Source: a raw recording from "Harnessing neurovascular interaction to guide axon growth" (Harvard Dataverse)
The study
The authors grow microvessels from human brain endothelial cells (hCMEC/D3) and human brain vascular pericytes in a collagen/hyaluronan gel, for use as a spinal cord injury scaffold. No neurons or axons are described in this assay.

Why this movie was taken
It is one of many recordings testing vessel barrier function. 4-kDa FITC-dextran is perfused through the gel, outside the vessels, with or without thrombin (a barrier-disrupting control), while several stage positions are imaged. This gel is read as grown without flow (static), with no thrombin named; day 5 per the paper. Grey is 488 nm fluorescence: GFP pericytes (bright cells) and dextran (diffuse) share one channel. Endothelial cells are unlabelled; cells or lumens that exclude dye would look dark. Single confocal plane, 59 frames, 61.1 s apart, 0 to 59.0 min, 0.82 µm per pixel. Time 0 is frame 1; perfusion onset and pump rate are unrecorded. Contrast is fixed, gamma 0.7; images are smoothed and shrunk. The movie is not registered, so drift can move cells or take them out of the plane. An abrupt view change at frame 29 is an imaging artefact (inferred sample or focus shift). Not every field need contain a lumen.

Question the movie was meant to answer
How does dextran fluorescence change over time in the gel and inside any microvessel lumen in this field?

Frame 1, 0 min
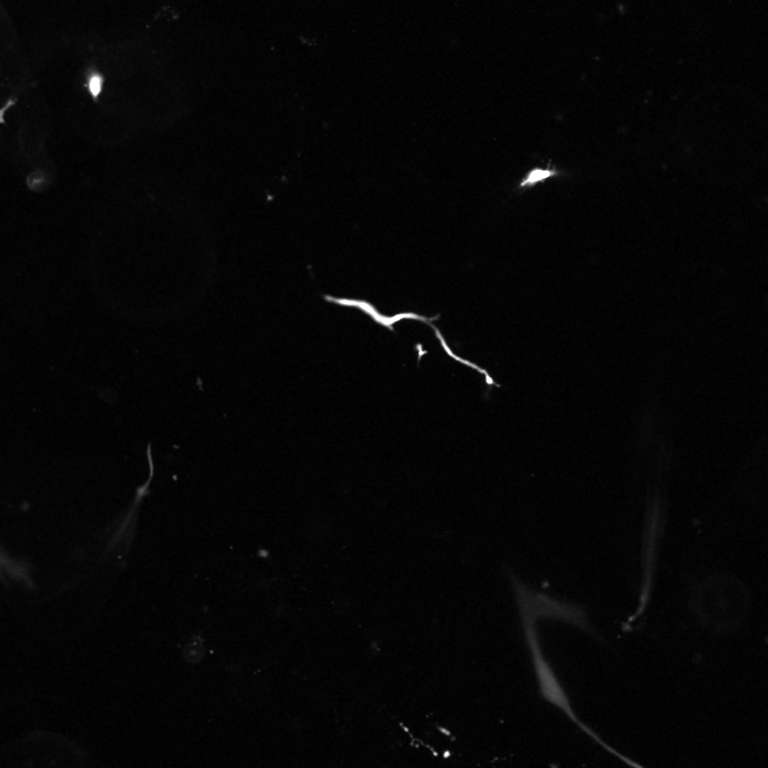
This gel is a simplified brain microvessel bed, in which hCMEC/D3 endothelial cells can assemble into tubes within collagen and hyaluronan, and pericytes can settle along them and support them. In brain endothelium generally, tight junctions seal the gaps between cells, so even a small tracer crosses slowly. A 4-kDa dextran should move easily through the gel's much larger pores. The assay therefore loads dextran outside the vessels and asks whether it enters any lumen: a tight wall should leave a dark space within a brightening gel, while a leaky one should let that space fill.

At this moment the matrix is almost black, so dextran has not reached this field in detectable amounts. Without it, an unlabelled lumen would look the same as gel, and barrier function cannot yet be judged. The visible signal is mostly pericyte GFP. One pericyte stretches a long, kinked, sparsely branched process through the matrix, others are compact, and a fainter one below extends forked arms, probably partly out of plane. Such spread shapes suggest adhesion to matrix or to unseen endothelium, but none clearly outlines a tube. The beaded fragments near the lower edge may be a thin process crossing the plane or cell debris.

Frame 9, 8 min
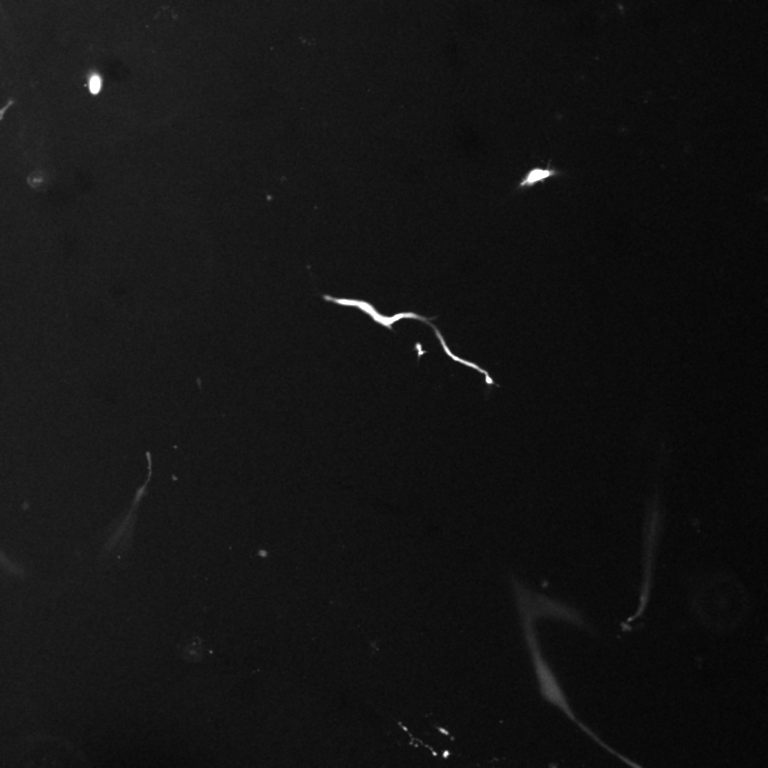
Dextran is now entering this field through the pores of the gel. The matrix glow is first noticeable at about 3 min, jumps between 3 and 4 min, then climbs more slowly. A second field of the same gel shows a similar early burst, so a pulse of delivery by the perfusion is a likely cause. The side of the compact upper-left pericyte is four to five times brighter than the opposite edge, so the dye probably arrives from that side. In collagen gel, 4-kDa dextran diffuses only slightly slower than in solution, where it moves at about 135 µm²/s (PMC3842966). Diffusion alone would then need roughly 25 min to cross this field, so a steep gradient at 8 min is expected.

As the matrix fills, a few faint dark patches emerge, including one beside that compact pericyte. They are probably volumes that exclude dye, such as unlabelled endothelial cells or a vessel cut across, but they are too small and soft to call lumens. A broader, soft-edged pocket at the lower edge also stays about half as bright as the gel just above it, perhaps a place where the plane leaves dye-loaded gel. Barrier function remains untested here.

The pericytes largely hold their shapes and positions. The lower-left process ends about 5 µm short of its starting point, which could be retraction or a small focus shift.

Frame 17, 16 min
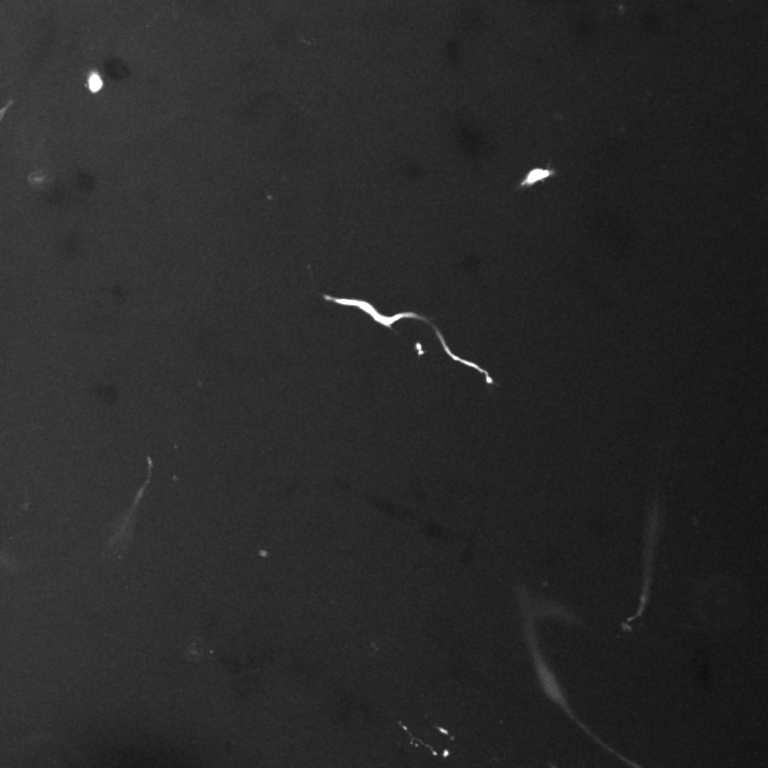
Dextran keeps accumulating in the gel, and the growing contrast now reveals the unlabelled volumes that exclude it. The matrix brightens steadily across the whole field, with the opposite side rising too but still lagging, so dye supply continues and has not levelled out.

The patch beside the compact upper-left pericyte is now distinct, and many similar rounded patches have emerged elsewhere, most about the size of one or a few cells. They were probably there all along. Intact plasma membranes would keep out 4-kDa dextran, so many are probably single endothelial cells. Below the long pericyte, several elongated patches line up obliquely, perhaps an endothelial cord or a thin vessel grazed by the plane. None shows a wall enclosing a clear lumen, so their darkness cannot yet be credited to tight junctions.

The long pericyte holds its shape. The lower-left process again ends slightly shorter, but fading of other out-of-focus processes makes a small focus drift as plausible as retraction.

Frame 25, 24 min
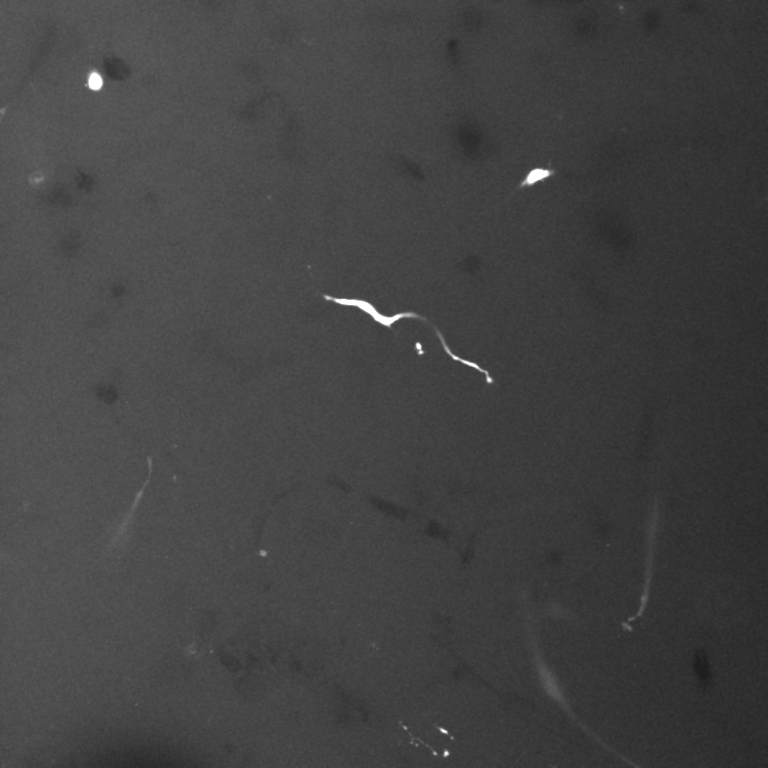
Dextran is still loading the gel, with no plateau yet. The matrix brightens at every step, slightly faster than before, and the far side reaches about half the brightness of the near side, so the supply still comes from the upper-left pericyte's side while the gradient levels.

Against this brighter matrix, the dye-excluding volumes stay put. The oblique row below the long pericyte reads as several separate, spindle-shaped bodies, which fits a cord of endothelial cells better than one open tube. A broader cluster of rounded bodies, over 100 µm long, stands out near the lower edge and is probably a group of unlabelled cells. A thin, curved dark strand beside the row ends at a small bright spot and may be a fine cell process. No patch fills: most keep the same darkness relative to the gel. Intact cells would also stay dark, so this says little about junction tightness.

The right-hand pericyte process now appears to continue upward as a faint dark streak, probably a weakly fluorescent stretch of the cell that excludes dye. The long pericyte is unchanged. The lower-left process, whose tip drew back about 10 µm by 16 min, now keeps that tip in place while its blurred end fades into the rising dye; a short retraction that stopped and a focus drift remain equally possible.

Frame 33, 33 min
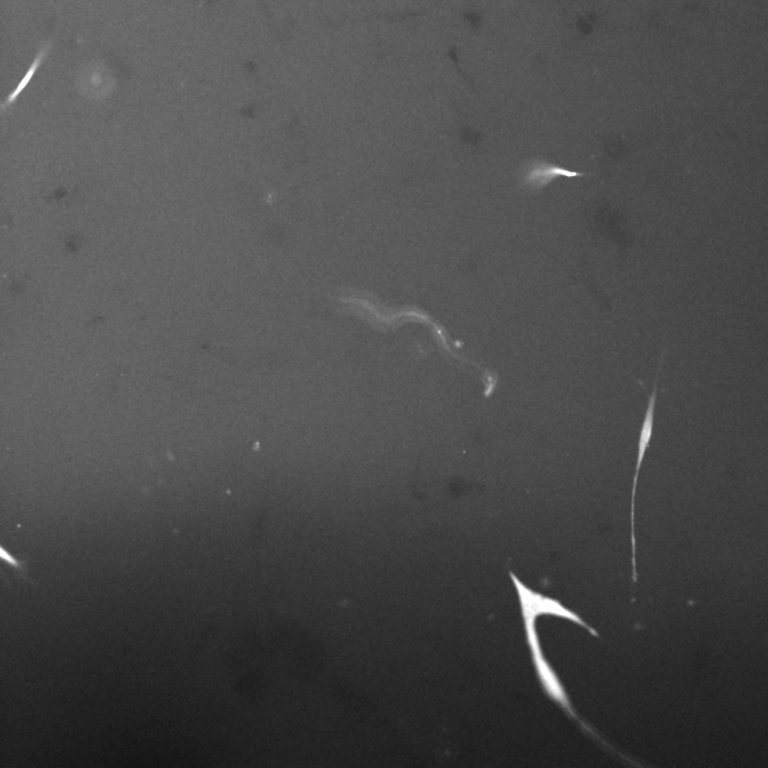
Dextran keeps loading the upper gel without a break, while the plane slips to a different depth. The upper matrix rises smoothly through the shift and then on to 33 min at only slightly less than its earlier pace, so the same loading process continues there.

The cells do not appear to have remodelled. The view changes in two steps at about 27.5 and 28.5 min, too abruptly and widely for cell movement, and another field of the same gel shifts within the same minute, so the gel or stage probably moved. The forked pericyte sharpens at the first step, then shows two thick arms and a long tail, confirming it lay out of plane before. The right-hand process leads to a slender, spindle-shaped pericyte body lying along the earlier dark streak, which supports the streak belonging to this cell. The long pericyte has blurred, not retracted, and the oblique row's disappearance is not dye filling its cells.

The broad dim zone below grows out of the small dark pocket that was already at the lower edge. It takes over the lower field within two frames and is slightly dimmer still a few minutes later, so it probably marks where the new plane leaves dye-loaded gel, such as a gel edge, rather than dye washout. Only there are intensities before and after the shift not comparable. No lumen is evident.

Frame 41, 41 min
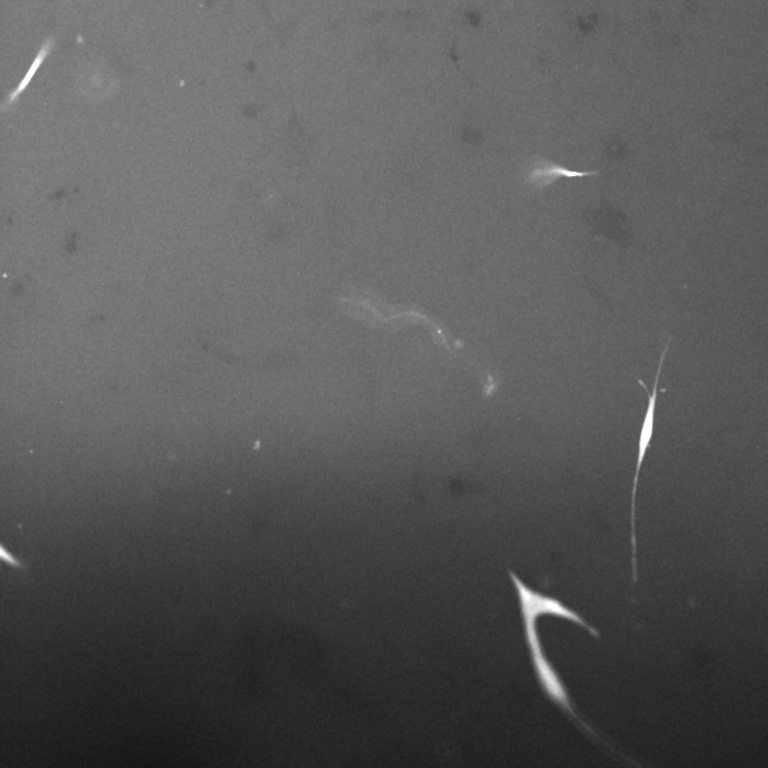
Dextran is still accumulating in the upper gel, which brightens by roughly 30% on the left and more on the right, without a plateau. The right side still lags, so the supply from the upper-left side continues, but the gradient keeps levelling.

The lower dim zone gains far less, and its half-brightness edge creeps 25 to 60 µm upward into the loaded gel, opposite to an advancing dye front. In a porous gel, 4-kDa dextran could diffuse a few hundred micrometres in this time and should instead have evened out the step. A plane still sliding out of dye-loaded gel fits better than a slowly filling region. The forked pericyte's GFP stays bright within the zone, arguing against simple loss of illumination.

The right-hand pericyte now shows a longer upper process and a short side branch, and the upper-right one looks about 10 µm longer, but the long pericyte fades and the forked cell softens at the same time. Slow focus drift explains all of these better than outgrowth. Dye-excluding patches remain dark. A dark spot beside the upper-right pericyte is resolving into a small ring with a paler centre as it comes into focus, but its nature is unclear and no patch encloses a recognisable lumen.

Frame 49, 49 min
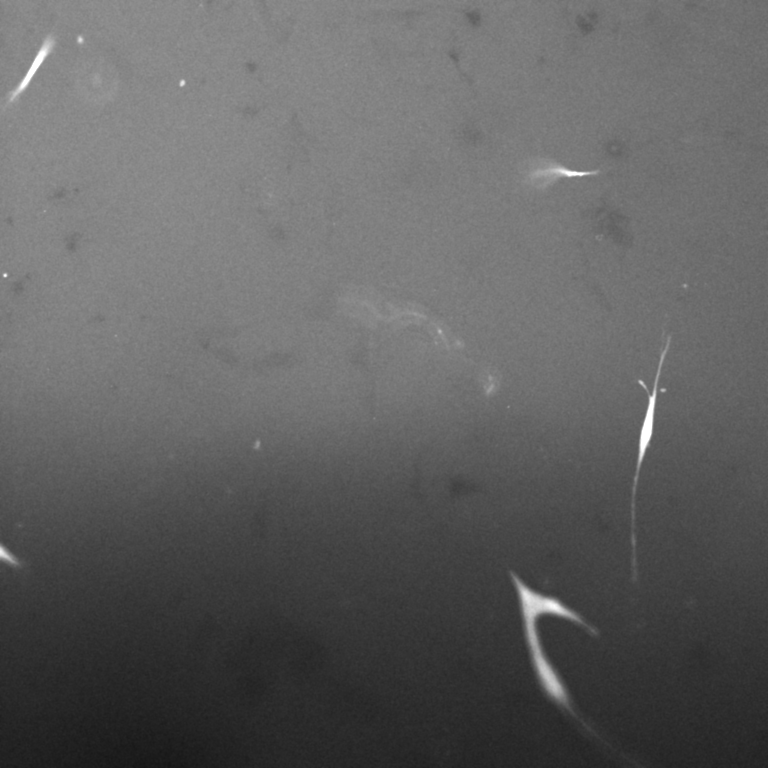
The gel is still taking up dextran, but more slowly. The upper left gains about a quarter less per minute than in the previous interval, while the right side now brightens slightly faster than the left. Uptake is therefore slowing first nearest the apparent source, as expected when a gradient levels out, though no plateau is reached by 49 min.

The lower zone gains only slightly. Its edge creeps another 10 to 20 µm upward into the bright gel, more slowly than before. This again goes against an advancing dye front and fits a plane that is settling after the shift.

The dye-excluding patches keep their positions and outlines, including the broad irregular one below the upper-right pericyte. Its persistence fits intact cells, perhaps a small endothelial cluster, but it has no clear wall or open interior, so it says little about junctions. Faint dark strands below the long pericyte are slightly easier to see, probably thin unlabelled processes.

The pericytes show no convincing migration or outgrowth. The right-hand cell keeps its side branch. The long pericyte dims and appears double-edged while nearby specks sharpen, so continued focus drift is likelier than retraction, and those paired edges should not be read as a lumen.

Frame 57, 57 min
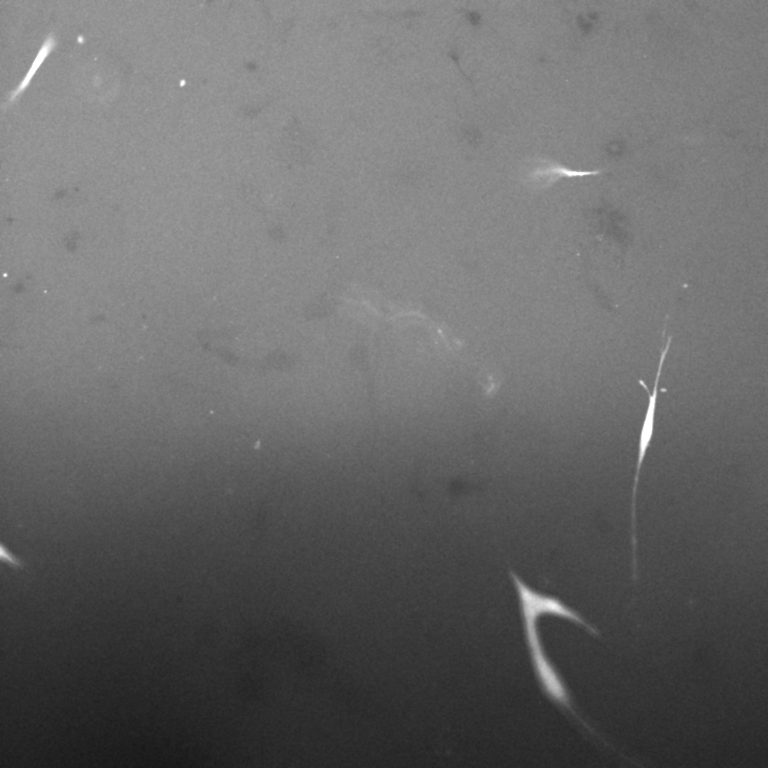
Dextran is still entering the gel near the end of the recording, at a further reduced rate. The upper left now gains a little over half as much per minute as at its fastest, while the upper right gains slightly more and reaches about 80% of the left's brightness. Loading is slowing and levelling but has not plateaued. The lower zone gains little, and its edge has almost stopped creeping upward, consistent with a plane that has nearly settled.

The dye-excluding patches have not filled as a group. The broad one below the upper-right pericyte keeps the same darkness relative to the gel; during the drift some others have faded while a spindle-shaped one left of the long pericyte has deepened, as small changes of depth would cause. A faint curved strand leading down from the broad patch may be a thin process of an unlabelled cell.

A dark ring beside the upper-right pericyte, about 20 µm across overall, has a centre nearly as bright as the gel. It could be a small tube cut across with dye inside, or a single cell with a pale centre. The centre does not brighten relative to the gel in this interval, and it emerged as the ring came into focus, so it gives no evidence of leakage.

The pericytes keep their shapes and positions, while the long one stays blurred. This field documents gel loading and cell exclusion, but with no identifiable lumen it cannot show whether the endothelial barrier is tight.

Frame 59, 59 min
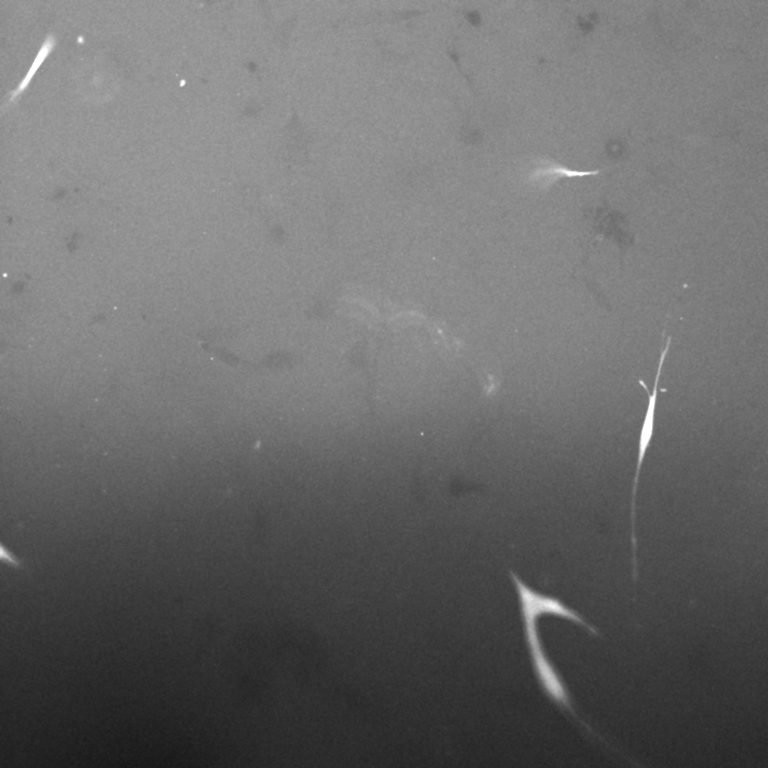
Dextran is still loading the gel in these last two minutes. The upper matrix gains about 2 to 4%, well above its frame-to-frame flicker and at much the same rate as just before, so uptake has slowed since its fastest phase but has not finished when the recording ends. The dimmer lower zone rises by a similar small fraction.

The cells do not visibly change. The right-hand and forked pericytes keep their shapes and positions, and neither the long pericyte nor the dye-excluding patches sharpen or blur measurably, so the plane appears steady. Two elongated patches to the left of the long pericyte remain joined by a thin dark strand, probably endothelial cells linked by a process, or one stretched cell. The dark ring beside the upper-right pericyte keeps its dark rim and pale centre, with no clear sign of dye newly entering it.

The recording ends with excluded volumes still dark and no identifiable lumen, leaving endothelial barrier function untested here.

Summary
In this gel, 4-kDa dextran loads the porous matrix while intact cells keep it out, so unlabelled endothelial cells become visible as dark volumes. At 0 min the matrix is nearly black and pericyte GFP dominates. Dextran becomes noticeable at about 3 min with a brief jump, then rises with increasing pace to 24 min, brighter on the upper-left side, which suggests supply from there by diffusion, perhaps with slow flow. By 16 min many excluded patches stand out, probably single endothelial cells or small clusters. An oblique row below the long pericyte reads as separate spindle-shaped bodies by 24 min.

At about 28 min the plane slips to another depth, so cell shapes cannot be compared across it, but the upper matrix keeps rising smoothly through the shift. Its uptake then slows to a little over half its peak rate on the left by 57 min, the right side catches up to about 80% of the left, and no plateau is reached. A dim zone, grown from a small dark pocket at the lower edge, gains little, and its edge creeps upward rather than filling. Excluded patches show no consistent filling. Pericytes show no convincing migration or outgrowth, and most apparent changes fit focus drift; one lower-left process may have retracted about 10 µm before 16 min.

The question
The movie answers the question for the gel, except in the lower zone. Upper-gel fluorescence rises from near black at 0 min, reaches a little over 40% of its final level on the left and under 30% on the right by 24 min, continues across the shift, and is still gaining 2 to 4% between 57 and 59 min. The lower zone cannot be compared across the shift.

For lumens, it gives no answer. No dark space is enclosed by a recognisable vessel wall at any time, and patches that stay dark at 49 and 59 min could simply be intact cells. A dark ring about 20 µm across has a pale centre, but it emerged as focus changed and could be a small tube or a single cell. Neither a tight nor a leaky endothelial barrier can be inferred. In other work, hCMEC/D3 monolayers form only moderately restrictive barriers (PMC7449095), so a tight wall should not be assumed.

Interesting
1. The endothelial cells may be dispersed or in short cords rather than open tubes. Spindle-shaped excluded bodies line up at 24 min, and two others appear joined by a strand from about 41 min to the end. This could mean tube formation is incomplete in this static gel, though one plane could miss lumens. Confidence is low to moderate; CD31 and collagen IV staining with z-stacks would test it.

2. The lower dim zone probably marks where the plane leaves dye-loaded gel. It expands abruptly at the shift, its edge then creeps upward into bright gel and slows as the focus settles, and another field of the same gel shifts at the same time without such a zone. A denser region that limits dextran is less likely but not excluded. Confidence is moderate; matrix reflection imaging, z-stacks and local FRAP would separate these.

3. Some pericytes may lie in matrix without vessel contact. The right-hand and forked cells stay spread and still after 33 min, with no tube visible beside them. They could be unrecruited, or touching endothelium out of plane. Confidence is low; endothelial labelling and longer, registered 3D imaging would tell.

